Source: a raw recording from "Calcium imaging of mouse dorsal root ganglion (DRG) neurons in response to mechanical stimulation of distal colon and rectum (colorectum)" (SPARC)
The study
The authors image whole ganglia, ex vivo and still connected to the colorectum, to characterise how colorectal sensory neurons respond to mechanical and chemical stimuli and where they lie in thoracolumbar and lumbosacral DRGs.

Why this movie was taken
It is one of many recordings across mice, ganglia and stimuli, not chosen for what it shows. It films the T13 ganglion of a male mouse (9.4 weeks, saline group). VGLUT2 sensory neurons express GCaMP6f (brighter when calcium rises); only a small share of a ganglion's neurons serve the colon. The stimulus, inferred from the file name, is probably graded distension (15 to 60 mmHg); onset times are not recorded. Top: widefield fluorescence, reduced in size. Bottom: same field, aligned, each spot's rise over its baseline relative to its surroundings (black none, white 5%), lightly smoothed in space and time. It hides field-wide changes; focus shifts, movement or debris can light it up, and rings or crescents when tissue shifts are probably dust. 175 frames, 0 to 34.8 s (about 0.2 s apart), one in 20 kept, so brief events can be missed. Scale not recorded.

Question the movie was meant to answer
Do any neurons in this ganglion change their calcium signal during the recording, and if so, where and when?

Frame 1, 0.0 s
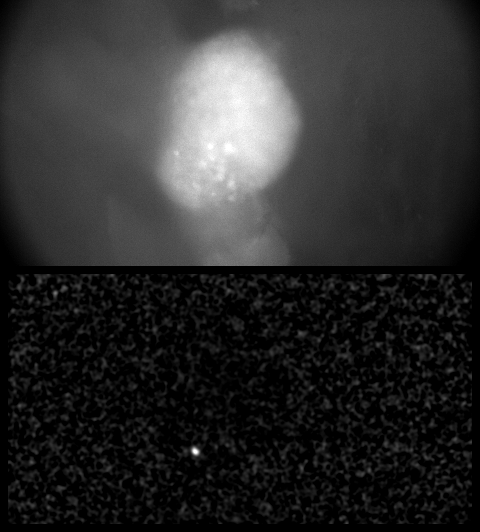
The T13 dorsal root ganglion houses the cell bodies of sensory neurons whose axons split, one branch running to peripheral tissue and the other to the spinal cord. A few of these neurons serve the colorectum. When the gut wall stretches, mechanically gated channels in their endings depolarise the membrane and can trigger spikes. Spikes that invade the soma open voltage-gated calcium channels, and GCaMP6f in VGLUT2 neurons brightens, then fades over a second or so as calcium is cleared. The experiment asks which somata respond when the colorectum is probably distended.

At the start, most of the ganglion is quiet relative to baseline. Its broad glow is probably resting GCaMP6f plus out-of-focus light and autofluorescence. Discrete bright somata cluster in the lobe nearest the attached nerve or root, but steady brightness may reflect high reporter expression, focus or poor cell health as much as activity. One soma-sized spot within this lobe already stands well above its baseline, so one neuron probably has raised calcium. With no earlier frame and no stimulus time, this could be spontaneous firing, the tail of an earlier response or slow decline from a high starting level; its time course should help separate these.

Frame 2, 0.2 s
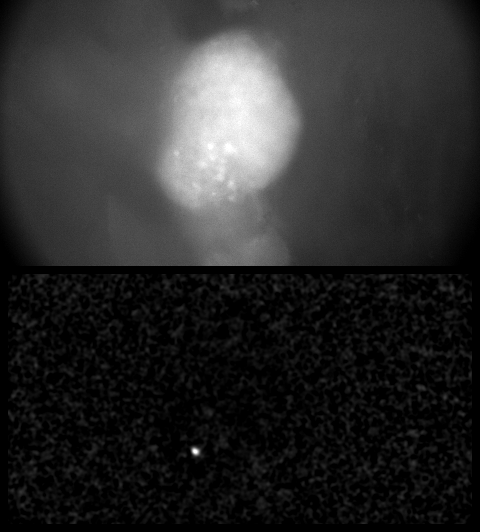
The same neuron in the nerve-side lobe still holds its calcium above baseline, and no other soma has joined it. Its signal stays in place with little change in strength and coincides with a faint discrete soma in the raw fluorescence, which fits a cell better than tissue shift. A steady level over 0.2 s is expected even if the neuron has stopped firing, because GCaMP6f and calcium clearance decay more slowly than this; temporal smoothing also blends neighbouring frames. The interval therefore cannot separate continued spiking from the start of a decline.

Elsewhere the ganglion shows only fine flicker, which also covers the cell-free surroundings, so it is noise rather than weak neuronal activity. Its slight dimming probably comes from the smoothing having more frames to average after the first. If the colorectum is being distended now, it has not recruited a visible group of neurons here.

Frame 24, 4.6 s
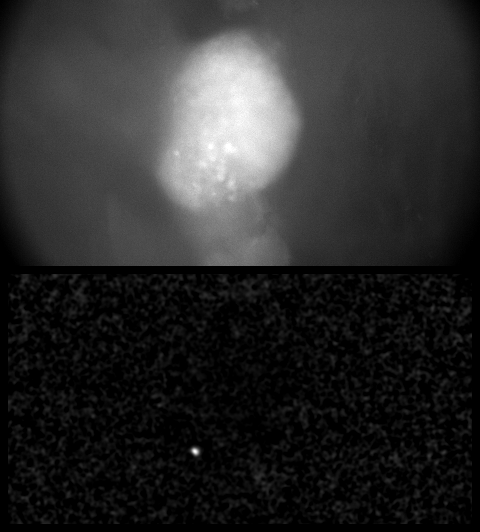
The neuron in the nerve-side lobe keeps its calcium above baseline through the whole 4.4 s, and it remains the only one. The level is not flat: it climbs to a maximum near 3.0 to 3.2 s, loses about a quarter of its contrast against the neighbouring tissue by 3.6 to 3.8 s, then recovers by 4.0 to 4.6 s. The change display, white at 5%, largely hides this, but the raw fluorescence shows it while steady neighbouring somata do not dip.

GCaMP6f can follow single spikes up to about 4 Hz in this kind of mouse ganglion preparation (PMC6513768), so a signal held for seconds argues against the tail of one short response, and a dip with recovery needs renewed calcium entry. Probably the soma is still firing at an uneven rate. A stressed cell with poor calcium control could also stay high, but would less readily rise again after a dip.

No other soma rises above the noise. Any distension in this period has therefore not visibly recruited new neurons, and the neuron's early signal cannot be tied to the stimulus.

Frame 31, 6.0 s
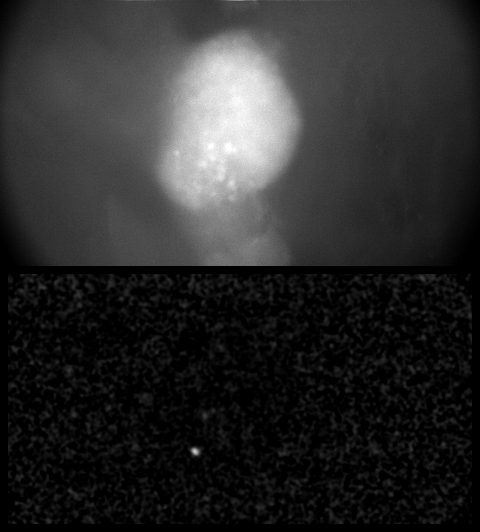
The same neuron still holds its calcium above baseline at 6.0 s, but the level swings. Its contrast against the surrounding tissue falls from about 7% to 5% near 5.0 to 5.2 s, returns to about 6.5% at 5.6 to 5.8 s and is falling again at 6.0 s. These swings are well beyond the scatter at quiet sites in the ganglion, and nearby steady somata do not share them, so a focus shift is unlikely. Rises that follow partial falls need renewed calcium entry, so uneven or bursting spiking is the best guess, and slow clearance of one earlier calcium load is unlikely. Rhythmic contraction of the gut wall could pace such bursts, but nothing here reports it.

A very faint patch appears beside the bright somata of the nerve-side lobe at 5.8 s and is still there at 6.0 s, barely above the noise. It could be the start of a weak calcium rise or a chance fluctuation. No second neuron can be called responsive unless this patch grows and then decays in place.

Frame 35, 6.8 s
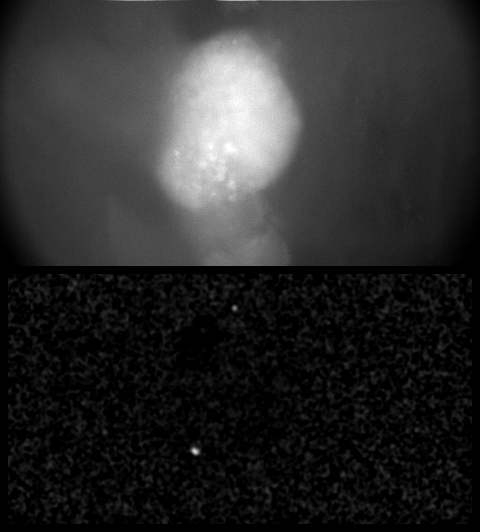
A second neuron is probably starting to raise its calcium at the pole of the ganglion opposite the nerve-side lobe. A compact spot appears in the change signal at 6.4 to 6.6 s and is stronger at 6.8 s, at a small bright point in the raw fluorescence. That point had already crept up by 1 to 2% since about 5 s, so calcium entry probably began gently and has now quickened, as it would if a spike train sped up.

A broad patch on the ganglion's upper flank falls below baseline over the same interval. It is a faint shadow, about 1% deep, probably from something out of focus passing over the tissue, and the tissue around the new spot does not change brightness with it. Fine structure stays equally sharp at both ends of the ganglion, so a focus shift is not supported. A bright particle remains possible; a later decay in place would favour a neuron.

The first neuron dips again near 6.2 to 6.4 s and is recovering by 6.8 s, another swing in a raised level. The faint patch beside the bright somata is gone by about 6.2 s, so it was probably not a response.

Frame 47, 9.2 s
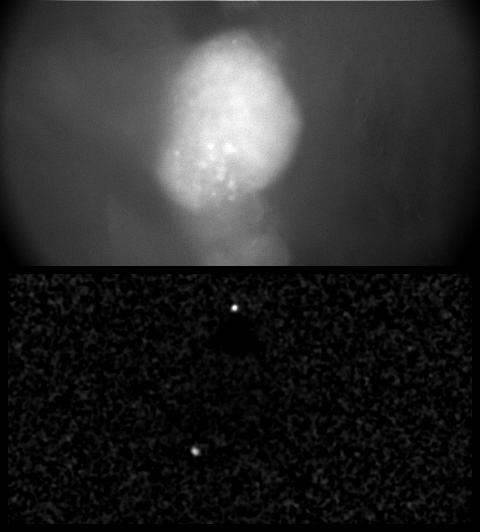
The second neuron, at the far pole, takes on more calcium in a second step. Its spot does not decay after 6.8 s as a single brief burst would; it holds near 5% above its opening level, with a slight dip near 8.0 s, then brightens sharply between 8.4 and 8.8 s to about 8 to 9% and stays there at 9.2 s. A fixed, compact spot that matches a small point in the raw fluorescence fits a soma whose firing resumes or speeds up, so that new calcium entry outpaces clearance. Rising distension could drive such a step, but without stimulus timing that is a guess.

The shadow over the tissue does not fade; it glides from the flank toward the midline and lies just beside this spot by about 9 s. The spot brightens in absolute terms while the tissue around it stays constant, so the shadow does not create the rise. It is probably an object drifting above the ganglion, not neuronal inhibition.

The first neuron strengthens again between 7.0 and 7.8 s, then weakens to a trough near 8.8 s and starts to recover. It therefore rises with the second neuron at first but falls during the second step, which gives no clear sign of one shared drive. No third soma joins.

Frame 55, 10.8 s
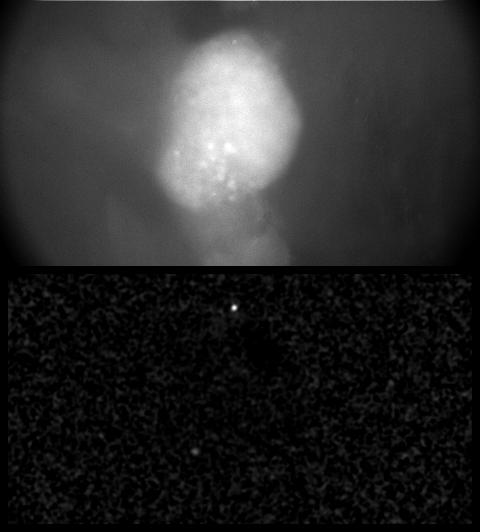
The first neuron, in the nerve-side lobe, is now losing its raised calcium after holding an uneven plateau for about ten seconds. It has one last upswing near 9.4 s, weakens through 10.0 and 10.2 s, and by 10.8 s keeps less than half of that level. A fall over one to two seconds is about the pace at which GCaMP6f dims once spiking stops and pumps and mitochondria clear calcium, so the plateau was probably sustained, uneven firing that has now stopped or slowed. This weakens the guesses of chronically raised calcium or slow clearance of one load. The lobe's steady somata keep their sharpness and contrast, so a focus change is unlikely to explain it.

The second neuron, at the far pole, stays strongly raised but also eases, by roughly a fifth between 10.0 and 10.8 s. The two fall together here, although only the first is heading for baseline, so a shared drop in drive is possible but not shown. The shadow moves away from the second neuron toward the opposite flank while its spot persists, so the signal does not simply track that shadow. No third soma joins.

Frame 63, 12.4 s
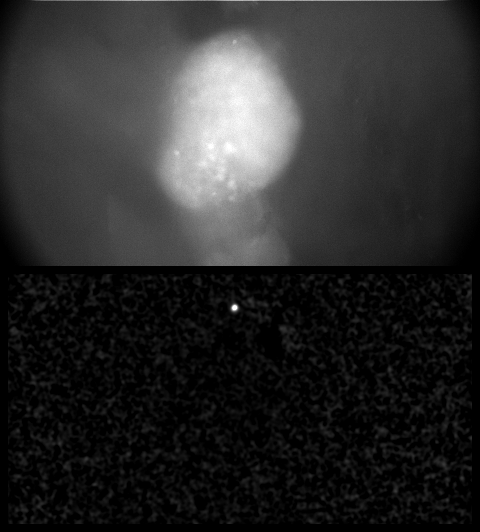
The first neuron, in the nerve-side lobe, nearly finishes clearing its calcium. Its faint spot at 10.8 s weakens slowly, is still just visible near 12.0 s and is at the edge of the noise by 12.4 s, when the raw fluorescence keeps about 1% of residual rise. The fall from its last upswing thus takes about three seconds with no rebound, as expected if spiking has stopped or almost stopped and pumps and mitochondria are removing the remaining calcium.

The second neuron, at the far pole, does the reverse: after a dip around 11.0 to 11.2 s, to about 6% above its opening level, its spot strengthens from 11.6 s and reaches about 10% by 12.4 s, higher than before the dip. With clearance this fast, such a recovery needs renewed calcium entry, probably from sustained or accelerating firing. A slowly adapting stretch afferent could behave this way, but so could a spontaneously active cell.

The shadow narrows as it reaches the opposite flank, having crossed the upper ganglion in several seconds, which fits drifting material, not neuronal inhibition. No third soma joins.

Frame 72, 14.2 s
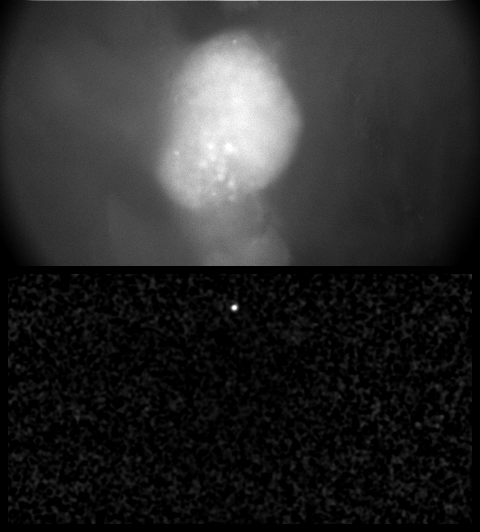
The second neuron, at the far pole, still holds its calcium well above baseline, now more than seven seconds after its first clear rise, but the level sags and starts to return. In the raw fluorescence it falls from about 10% above its opening level at 12.4 s to about 8% near 13.8 to 14.0 s, then turns upward by 14.2 s; the saturated core of the change display hides most of this. A shallow sag, instead of the collapse of the first neuron, suggests that firing slowed briefly without stopping. Fine tissue structure at this pole keeps its sharpness, so a focus change is a weaker explanation.

The shadow fades out at the opposite flank by about 13.2 s while the spot persists. This weakens the idea that one passing object produced both, although a stationary bright particle is not excluded.

The first neuron loses the last of its rise with no rebound, and no third soma joins, so there is still no sign of group recruitment.

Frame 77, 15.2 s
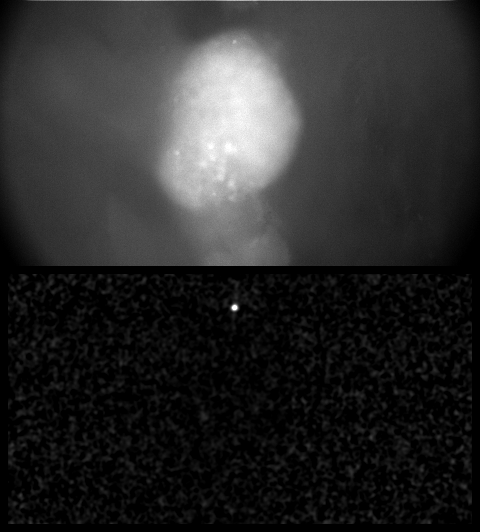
The second neuron, at the far pole, raises its calcium again through this second. Its spot is compact and fixed in every frame, and in the raw fluorescence it climbs from about 8 to 9% to nearly 11% above its opening level by 15.0 to 15.2 s, a little higher than at 12.4 s. A soma that had stopped firing would have dimmed noticeably in this time, as the first neuron did over one to two seconds. Continued calcium entry from ongoing, probably faster spiking is therefore the better guess. The preceding sag was a temporary slowing, so the cell is not simply adapting to a steady stimulus.

The first neuron remains at baseline. A very faint patch among the lobe's bright somata at 15.2 s is barely above the noise. It lies where a similar one flickered near 5.8 s, so a weakly active or out-of-focus neuron is possible there, but it does not count as a third response.

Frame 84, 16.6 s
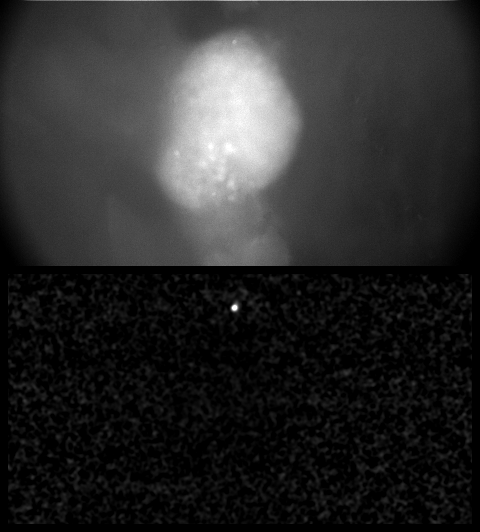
The second neuron, at the far pole, keeps its calcium raised with no clear change through these 1.4 s, so its elevation has now lasted about ten seconds. Its spot stays compact and fixed in every frame, and the small point in the raw fluorescence is still there, perhaps a little fainter. At 16.6 s the spot's edge looks slightly uneven with faint haze around it, more like a small tissue or focus shift than new calcium entry. The duration approaches that of the first neuron's plateau, and continued spiking that balances clearance remains the better guess. A steady signal alone, however, cannot exclude a bright particle lodged there; only a smooth decay in place would help.

The very faint patch in the nerve-side lobe lingers to about 15.6 s and is lost in the noise by 16.0 s, without growing into a response. The first neuron remains at baseline, and no other soma is recruited.

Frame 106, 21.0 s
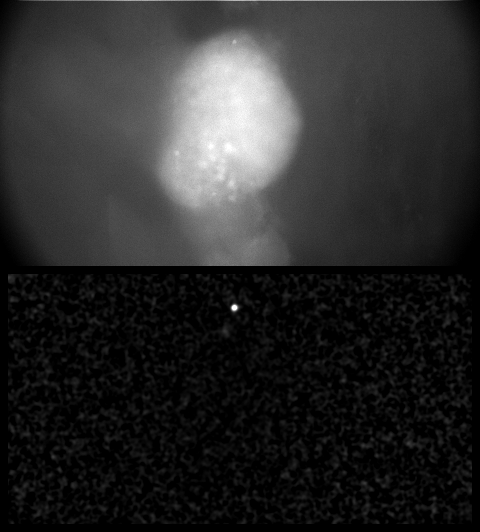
The second neuron, at the far pole, keeps its calcium high across these 4.4 s, so its elevation has now lasted over fourteen seconds, longer than the first neuron's plateau. Its raw fluorescence reaches its highest level so far near 17.4 s, about 12% above where it began, eases slightly near 19 s and then holds at about 10 to 11%; the saturated display hides most of this. Sustained spiking that balances clearance could do this, but so could poor calcium control in a stressed cell. A lodged bright particle would more likely stay constant than dip and recover in place, as this signal has done several times.

A faint, diffuse patch emerges a short way from this spot, toward the ganglion's centre, by about 18 to 19 s and is still faintly there at 21.0 s. It could be a weak calcium rise in a deeper, out-of-focus soma: in another recording of this ganglion at a different focal depth, a small compact spot flashes repeatedly at the same place. No discrete cell is evident in the raw fluorescence here, so the source remains a guess.

The first neuron stays at baseline.

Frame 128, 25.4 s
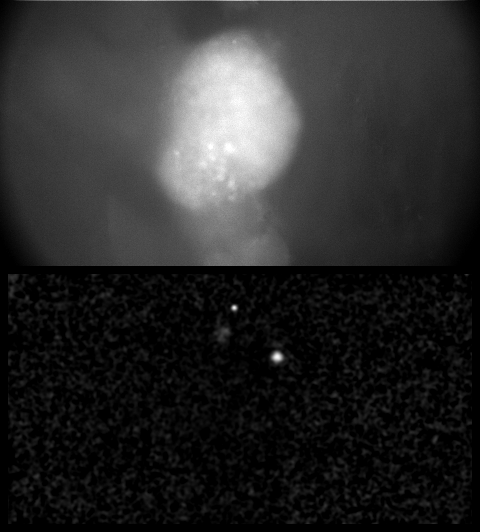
A third neuron takes on calcium, on the ganglion's flank between the far pole and the middle. Its spot is absent at 24.0 s, weak at 24.6 s and strong by 25.4 s, when it is about 5% above baseline. A rise over about a second fits calcium entering faster than it is cleared during a spike train. The spot is broader and softer than the second neuron's and has no distinct soma in the raw fluorescence, so the cell probably lies deeper. A separate distension recording of this ganglion at another focal depth shows a spot at the same position that also starts to rise near 24 s, while a shear-flow recording shows none there at that time. This argues strongly against debris and suggests, without proving, that the cell is locked to the stimulus protocol.

The second neuron, at the far pole, is now losing signal: from about 22.5 s it falls, and by 25.4 s it keeps little more than half of its high level. Its firing has probably slowed. The diffuse patch nearby persists, stronger than at 21.0 s, without resolving into a cell.

The staggered onsets could reflect different thresholds or independent spontaneous firing; the repeated timing favours a stimulus drive for the third cell only.

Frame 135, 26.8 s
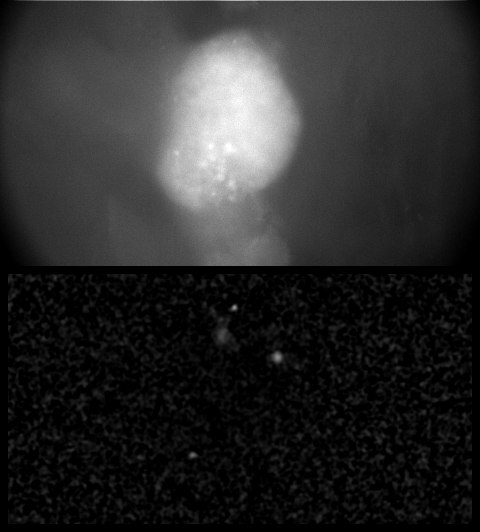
The third neuron, on the flank, is already clearing its calcium. Its spot holds near its peak to about 26.0 s, dims clearly by 26.4 s and is weak but still in place at 26.8 s, at about 3% above baseline. A rise over about a second followed promptly by a fall fits a short spike train: calcium entry stops, then pumps and mitochondria remove the load. Its fixed position and steady tissue sharpness leave little room for drifting material or a focus change.

The second neuron, at the far pole, keeps losing signal, so its firing has probably slowed further. The diffuse patch nearby surges as the third neuron peaks: it more than doubles between 25.2 and 26.2 s, then partly falls back. A surge and decay in one place makes a deeper, out-of-focus neuron more likely, perhaps driven at the same moment as the third.

A small, weak spot emerges in the nerve-side lobe, barely hinted at 26.6 s and clear of the noise at 26.8 s. It lies beside the first neuron's position, not on it, so it may be a neighbouring neuron starting to fire; one or two frames do not establish a response.

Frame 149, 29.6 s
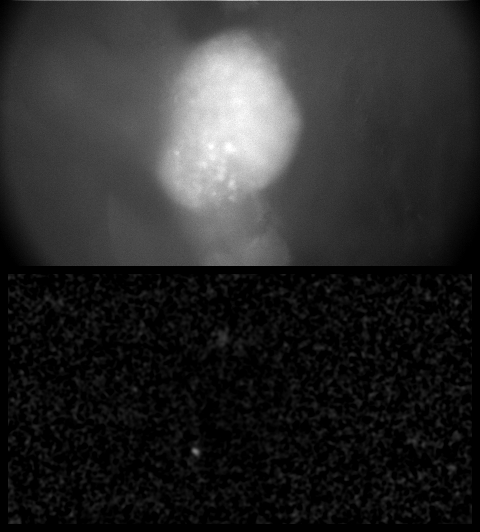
The first neuron, in the nerve-side lobe, takes on calcium again. After some fifteen quiet seconds, a spot is hinted at 28.8 s, is clear at 29.0 s and brightens to 29.6 s, centred exactly where the first neuron's plateau was and with the same size. It reaches somewhat under half of that plateau. The match in place makes renewed firing of the same soma much more likely than drifting material. The weak spot seen beside it at 26.8 s is a separate source and is gone by about 27.4 s; a brief spike burst in a neighbour could do this, but so short a signal stays a weak candidate.

The second and third neurons finish clearing their calcium. The third, on the flank, fades in place from 26.8 s, is faint by 27.8 s and is lost in the noise by about 28.6 s. A fall over some two to three seconds without rebound fits the end of a short spike train. The second, at the far pole, shrinks to a faint point by 27.8 s and is near its opening level by about 28.4 s. After some twenty seconds raised, this smooth decay in place favours a neuron that stopped firing over a lodged particle. The diffuse patch outlasts both and weakens by 29.6 s.

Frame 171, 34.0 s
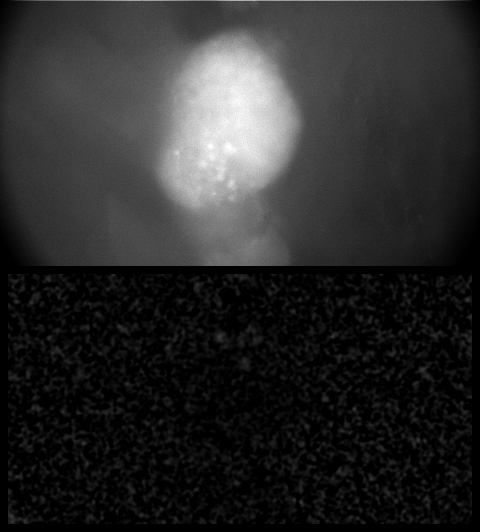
The first neuron, in the nerve-side lobe, clears its second calcium rise soon after it appears. Its spot is strong at 29.6 s, much weaker but in the same place at 30.4 s, faint at 31.0 s and lost in the noise by about 32 s. A fade over about two seconds, without drift, matches the way this cell cleared calcium at the end of its long plateau, so a brief spike train in the same soma is the best reading. It is not a new responding neuron. The same cell can thus fire for about ten seconds or for about one, which suggests that the length of its drive, not its calcium handling, set the difference.

The diffuse patch at the far pole weakens by 31.8 s, and by 34.0 s several faint patches lie across that pole. Fine structure there stays sharp, so a focus change is not evident; weak activity in several blurred cells or small fluctuations in out-of-focus light could produce them.

The second and third neurons stay near baseline, so the ganglion ends almost quiet. The few staggered rises, with no group recruitment, fit sparse colonic afferents with different thresholds, spontaneous firing, or a mixture; without stimulus timing, the recording alone cannot tell these apart.

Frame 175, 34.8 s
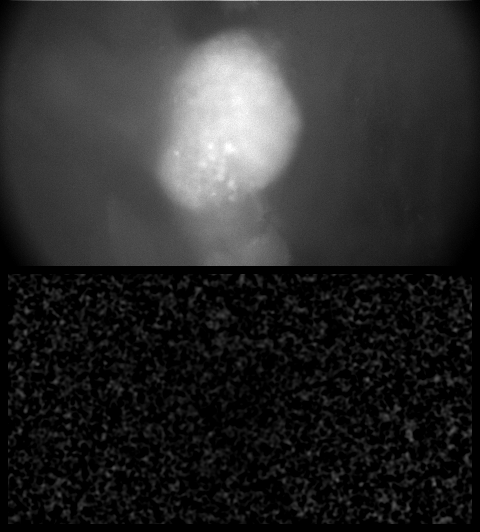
The ganglion ends quiet, with no neuron clearly raising its calcium in the last 0.8 s. The faint patches at the far pole hold in place, one slightly more distinct at 34.2 to 34.4 s, then weaken from 34.6 s and are hardly separable from noise at 34.8 s. Fading together suggests fluctuation in out-of-focus light more than independent clearance in several somata, although weak, blurred activity is not excluded. The stronger flicker at 34.8 s also covers the cell-free surroundings, probably because smoothing has fewer frames to average at the end, so it is not neuronal activity and could hide a weak signal.

Over the whole recording, three neurons changed their calcium: one in the nerve-side lobe until about 12 s and again from about 29 to 31 s, one at the far pole from about 5 to 28 s, and one on the flank from about 24 to 28 s. The diffuse patch near the far pole, strongest near 26 s, is probably a fourth, out-of-focus cell, and the lobe's brief flash near 26.8 s is a weaker candidate. The flank neuron's rise recurs at the same time in a second distension recording of this ganglion, so it is the best candidate for a stimulus-locked response; the others cannot be assigned.

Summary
The T13 ganglion holds sensory neuron somata, a few of which probably serve the colorectum. In such neurons, stretch of the gut wall can trigger spikes that reach the soma and open calcium channels, brightening GCaMP6f; pumps and mitochondria then clear the calcium. In this movie most of the ganglion stayed quiet, and a few isolated cells changed at different times. One neuron in the nerve-side lobe was already raised at 0.0 s, held an uneven plateau for about ten seconds with repeated dips and recoveries, fell to near baseline by about 12.4 s, and fired again more weakly from about 29.0 to 31 s. A second, at the opposite pole, crept up from about 5 s, rose clearly at about 6.6 s, stepped up at 8.4 to 8.8 s, peaked near 17 s at about 12% above its opening level, fell from about 22.5 s and was near its opening level by about 28.4 s. A third, on the flank, rose between 24.0 and 25.4 s and cleared by about 28.6 s. A diffuse patch near the far pole grew from about 18 s and surged at 25.2 to 26.2 s. Sustained, bursting and brief firing would probably explain these time courses, but spikes were not measured.

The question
Yes: three neurons changed their calcium, one of them twice, and a deeper, out-of-focus fourth is probable. The first neuron is raised at 0.0 and 6.8 s, at baseline by 14.2 s and raised again at 29.6 s; its first onset came before the recording. The second is emerging at 6.8 s, high at 14.2 s, smaller at 25.4 s and gone at 34.8 s. The third is strong at 25.4 s and gone at 34.8 s. A brief flash beside the first neuron near 26.8 s is weaker evidence. Focus stayed stable, and the shadow that crossed the upper ganglion between about 5.6 and 13 s does not account for the second neuron's rise. Stimulus times are not recorded, so a response to distension is not proven for any cell. The third is the best candidate: another distension recording of this ganglion, at a different depth, shows the same position rising and falling at almost the same time, and a shear-flow recording does not. Brief events may have been missed.

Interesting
The elevations lasted very differently, from about four seconds on the flank to over twenty at the far pole. The first neuron produced both a ten-second plateau and a two-second rise, so different drive explains the spread at least as well as different calcium handling. I am sure the durations differ and unsure why. Repeated, timed distension with single-fibre or patch recording would test it.

The first neuron's plateau swung up and down every one to two seconds while steady neighbours did not. I am fairly sure the swings are real, but not of their cause: bursting in the afferent or rhythmic contraction of the gut wall could pace them. Recording gut pressure at the same time, or blocking contraction, would separate these.

The third neuron's timing repeated across two distension recordings, and the diffuse patch surged with it near 26 s; in the other recording a compact spot at the patch's place flashed at that time too. This could mark a shared pressure step, published as 5 s each in the same kind of preparation (PMC6513768), but with so few events chance is not excluded. The second neuron overlapped both others, so the cells do not simply take turns. Unstimulated recordings and logged pressure would test this.

The lobe's cluster of brightest somata stayed bright, with no clear sustained rise among them. They may express more GCaMP6f, lie in better focus, or be injured and calcium-loaded. I am sure they are steady, but not of the cause. Viability dye, high-potassium depolarisation and staining for GCaMP would test this.

